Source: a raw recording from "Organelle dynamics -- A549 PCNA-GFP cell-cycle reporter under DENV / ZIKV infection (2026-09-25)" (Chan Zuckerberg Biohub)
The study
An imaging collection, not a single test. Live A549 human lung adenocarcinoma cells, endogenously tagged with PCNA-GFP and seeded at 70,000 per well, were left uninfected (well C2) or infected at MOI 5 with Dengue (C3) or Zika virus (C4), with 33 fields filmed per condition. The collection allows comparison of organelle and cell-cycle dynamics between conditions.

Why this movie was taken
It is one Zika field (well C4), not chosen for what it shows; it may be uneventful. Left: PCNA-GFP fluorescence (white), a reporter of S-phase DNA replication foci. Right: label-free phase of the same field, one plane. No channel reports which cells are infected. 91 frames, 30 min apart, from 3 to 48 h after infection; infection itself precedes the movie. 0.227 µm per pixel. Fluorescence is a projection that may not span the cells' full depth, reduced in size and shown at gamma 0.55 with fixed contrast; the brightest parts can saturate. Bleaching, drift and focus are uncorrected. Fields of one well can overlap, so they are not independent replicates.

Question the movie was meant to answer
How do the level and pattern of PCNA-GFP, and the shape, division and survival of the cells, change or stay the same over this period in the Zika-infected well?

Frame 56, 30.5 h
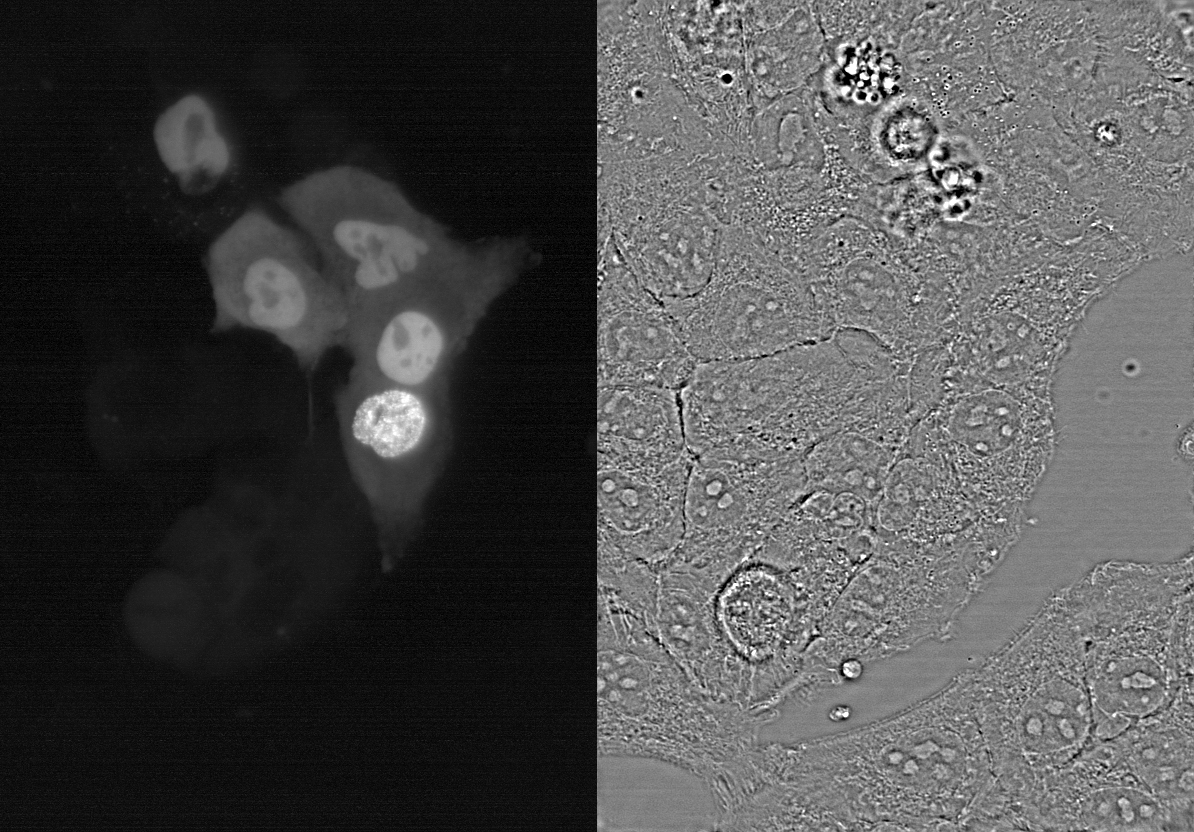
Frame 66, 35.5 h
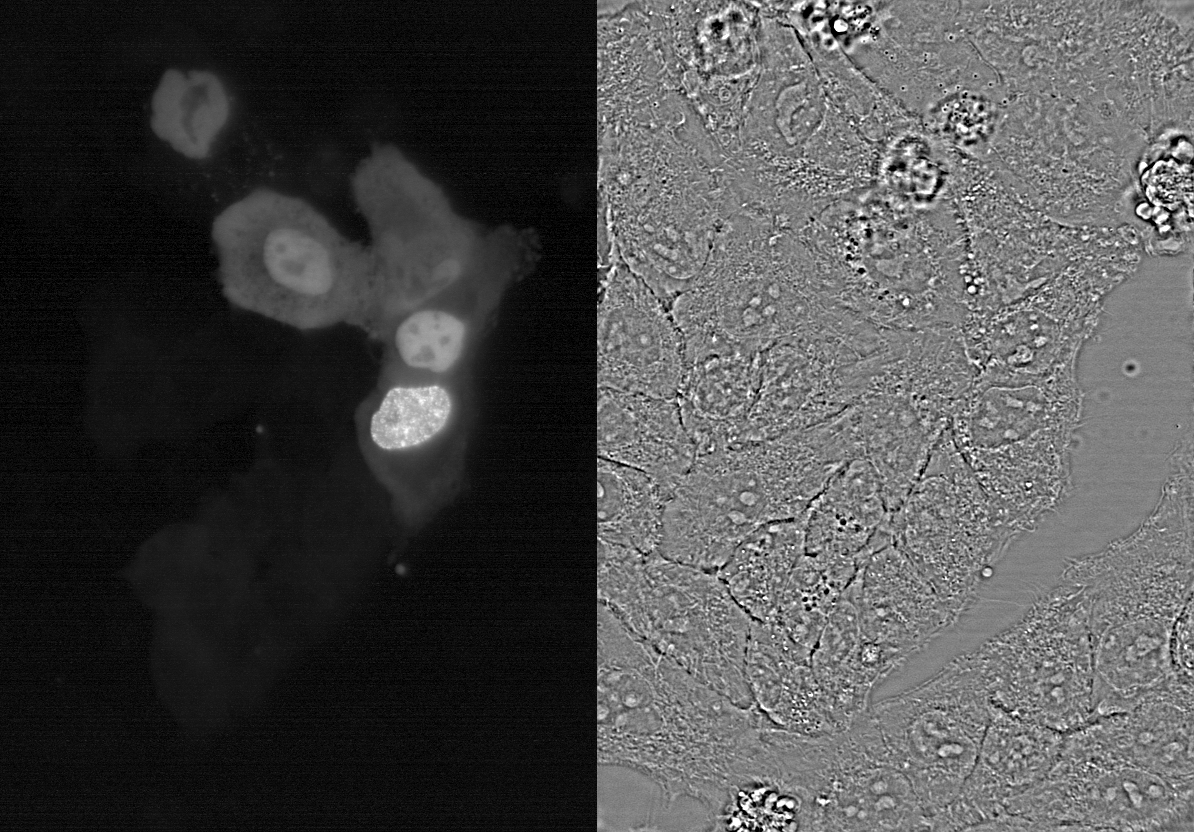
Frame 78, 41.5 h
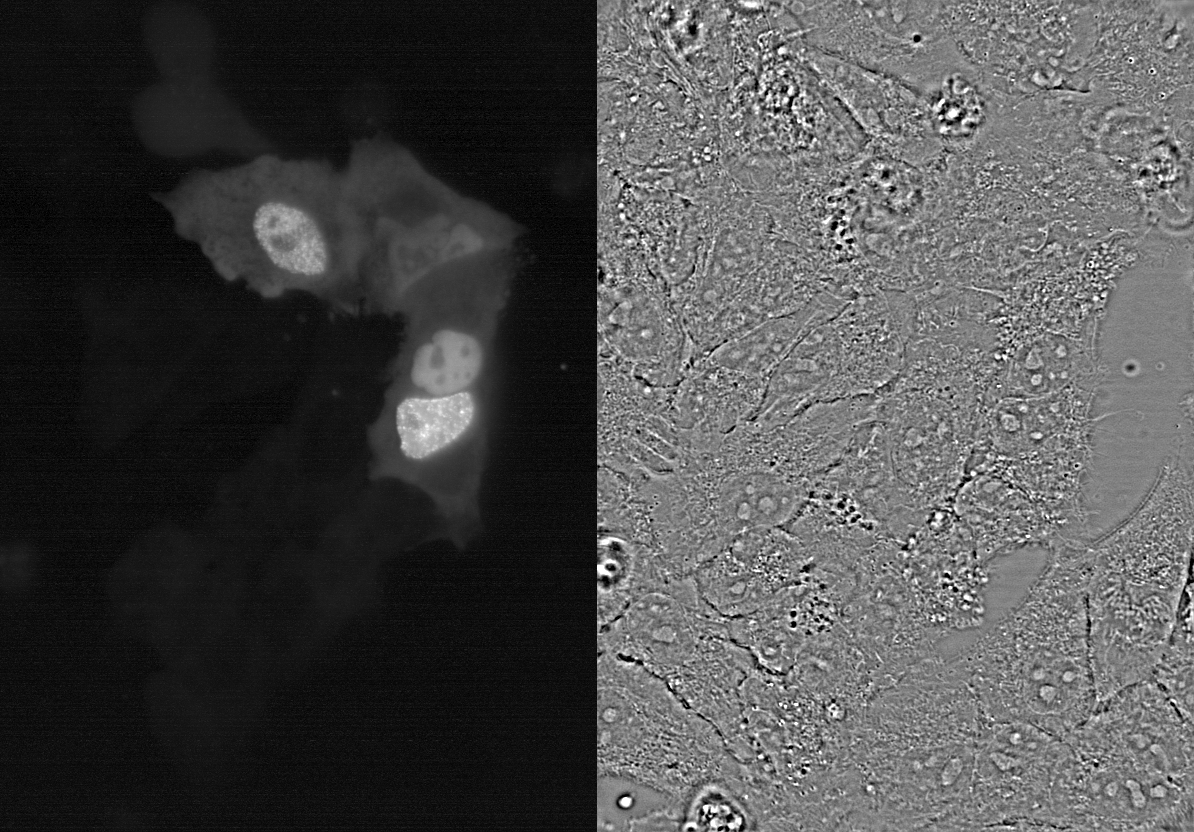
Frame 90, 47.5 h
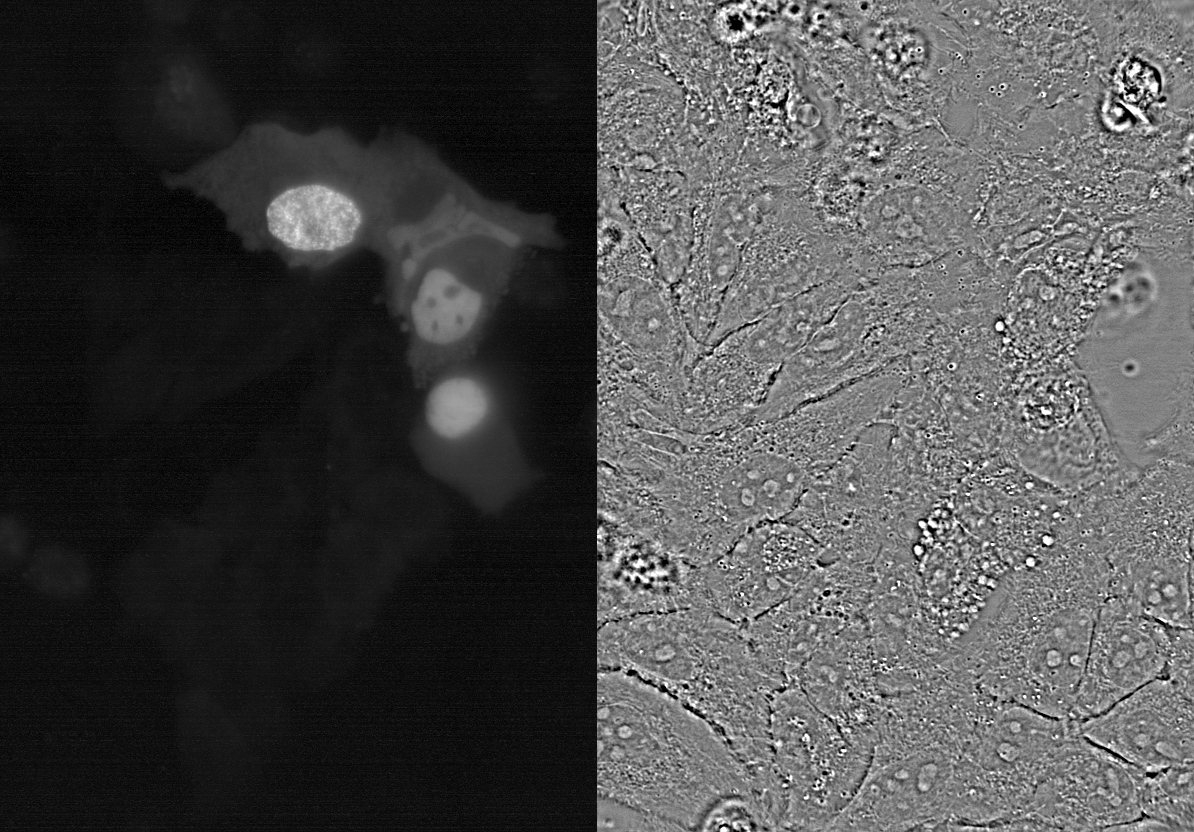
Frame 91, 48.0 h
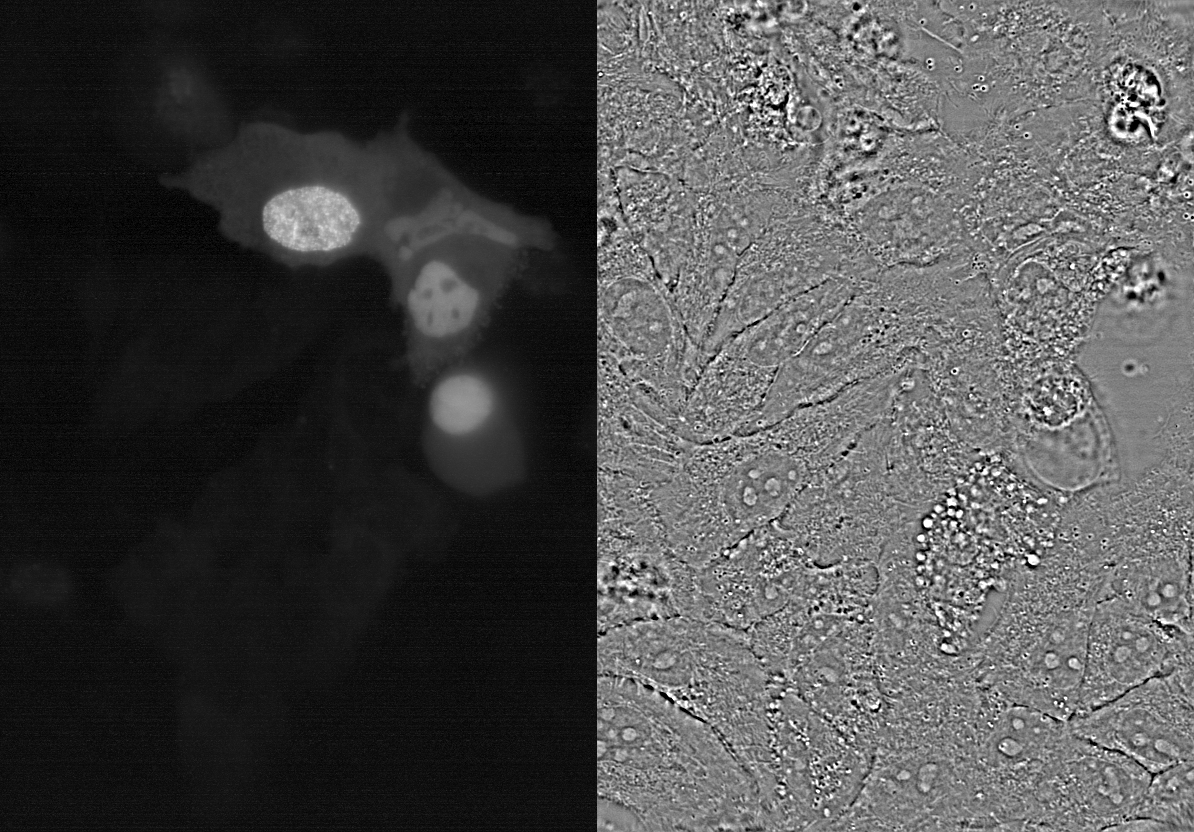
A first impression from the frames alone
A spread, living cell loses most of its nuclear PCNA in about two hours and needs many hours to recover only partly. Seen: the nucleus stands out clearly at 30.5 h, dims at 31 h and nearly matches the cytoplasm by 32.5 h, without rounding or a chromosome plate. A faint nuclear outline with excluded nucleoli returns only by about 38.5-39 h, and the cell is still attached at 48 h. Sister and neighbours keep their nuclear PCNA. This nucleus was already elongated from about 22-24 h and deeply lobed from 26 h, and the cell body was being drawn away from its sister as the loss occurred. Known: ruptured nuclear envelopes are usually resealed and refilled much faster than this. Inference: a mechanically weak, lobed nucleus may have ruptured and resealed badly, or import or PCNA stability failed in this one cell. The cytoplasm brightens only slightly, so degradation is not excluded.

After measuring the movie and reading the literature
One lobed nucleus abruptly loses its PCNA
In a dish exposed to Zika virus, one of five clearly glowing nuclei lost most of its contrast in a DNA-replication protein within two hours without dividing, mostly in two sudden drops while the surrounding cytoplasm brightened; a break in the nuclear envelope is the likeliest cause but was not tested.

No test of rupture itself was possible: there is no envelope or repair marker, and neither the 3D stack nor all fields of the wells were available. What follows separates what is seen from what is inferred.

Seen: in the Zika well, one daughter of a division at about 20.5 h has an elongated, later deeply lobed nucleus. It is 1 of 5 bright nuclei in the field, and the only one that loses its PCNA contrast at 30-33 h. It does so without rounding or a plate. Most of the loss comes in two 30 min intervals: N/C 2.57 to 1.79, then 1.57 to 0.91 (jitter SD 0.04-0.12). The nucleus falls from 239 to 115 while the cytoplasm rises from 93 to 126.

Against a clean account: the hand-outlined cell sum falls 10% by 32.5 h and 23% by 34.5 h, and the sister nucleus dims 18% in the same two hours. Bleaching or partial loss therefore contributes, although neither matches the target's 52%.

Could the projection have produced it? Partly. The archive's projection may not span the full depth, and a flattening nucleus would look dimmer. Persistent nucleolar holes and brighter cytoplasm argue against this as the whole cause. Overlap with neighbours makes the sums approximate. Gamma was undone; 30 min sampling hides the moment of loss.

Inferred: abrupt loss from a misshapen nucleus, with matching cytoplasmic gain and a frayed lobe just before, best fits interphase nuclear-envelope rupture, about 65%. The nearest paper opened reports bleb formation within 12 h of mitosis and repeated ruptures, with repair in about 10 min (PMC13761373). Here, in contrast, nuclear signal stays flat to 48 h, and N/C reaches 2.3 only because the cytoplasm dims. That corrects the claim of a partial nuclear recovery. The slowness is not diagnostic. Of two uninfected post-mitotic nuclei, one refilled at 0.07 per hour, like this cell, and the other at 0.43; this cell's own earlier rate was 0.17.

Untested: any role of Zika. It indents nuclei and degrades nucleoporins, and a dim oval lies beside this nucleus, but it does not deepen steadily and control cells show dim zones too. No clear repeat appeared in 5 other movies, coarsely sampled. One cell gives no rate.

Verdict: a real, abrupt loss of nuclear PCNA in one cell, probably an instance of a known process. What remains new is a single example in a Zika-exposed A549 well, without restored nuclear signal 15 h later.

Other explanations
1. Import failure or leaky pores, for instance by viral nucleoporin cleavage: about 15%. For: published for Zika in Huh7 (PMC7354628); nuclear signal never recovers. Against: stepwise 30 min drops in one nucleus.
2. Flattening, tilting or leaving the projected depth: about 9%. For: the nucleus changes shape, the cell outline grows from 11674 to 13579 px by 32.5 h, and a thinner nucleus would look dimmer. Against: nucleolar holes stay visible and cytoplasm brightens.
3. Degradation as the main cause: about 5%. For: summed signal drops 10-23% and cytoplasm later halves. Against: cytoplasm rises during the nuclear loss.
4. Early cell death: about 4%. The cell is attached at 48 h; dying cells in Zika fields round and fragment.
5. Mitosis or abortive mitosis: about 2%. No rounding or plate.
Why the nucleus is weak is untested: viral compartment, faulty post-mitotic shape, or stretching. A dim juxtanuclear oval is present before loss (0.82 of cytoplasm at 29.5 h), 0.57-0.61 at 41.5-44.5 h, but 0.75-0.78 again at 46.5-48 h, so it does not deepen steadily. Uninfected cells have dim juxtanuclear zones too.

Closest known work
Nearest opened: PMC13761373 (passages): NLS-GFP time-lapse; nuclear blebs typically form within 12 h of mitosis and lead to multiple ruptures, with rupture and repair about 10 min. Same: misshapen nucleus about 10 h after division, repeated abrupt loss. Differs: mouse fibroblasts and HT1080, NLS-GFP, no virus, quick repair. Left as new: one example with endogenous PCNA-GFP in a Zika-exposed A549 well, with nuclear signal still unrecovered at 48 h.
PMC12669966 (abstract passages): bleb rupture and lamin B1 loss; no virus.
PMC8699624 (passages): Zika compartment makes nuclei bean-shaped by 24 h; no leakage in the passages read.
PMC7354628 (passages): Zika and Dengue NS2B3 degrade nucleoporins in Huh7; not live, no abrupt loss in passages read.
Not opened, abstracts only: PMC8928808 (curvature and rupture); PMC11123513, PMC8657813, PMC12715200 (repair); PMC9287670 (Zika displaces FOXG1); PMC8657697 (adenovirus permeabilises the envelope).

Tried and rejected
Bleaching: cannot explain a 52% loss in 2 h, though neighbours dim 4-18% over the same period. Saturation: target is below it. Mitosis: no rounding or plate. Reading slow recovery as proof of failed resealing: not accepted; but reading it as normal PCNA behaviour is also weak, as 1 of 2 control nuclei refilled quickly. Upper-left nucleus at frames 76-77: a different event, as it first condenses to a round ball. Dim nuclei in Dengue 0146 and control 0221: post-mitotic in those close-ups. Zika 0221 frames 46-54: ambiguous. Target nucleoli in phase: could not be followed reliably. Not run: z-stack integration, rupture markers, event rates across all fields.

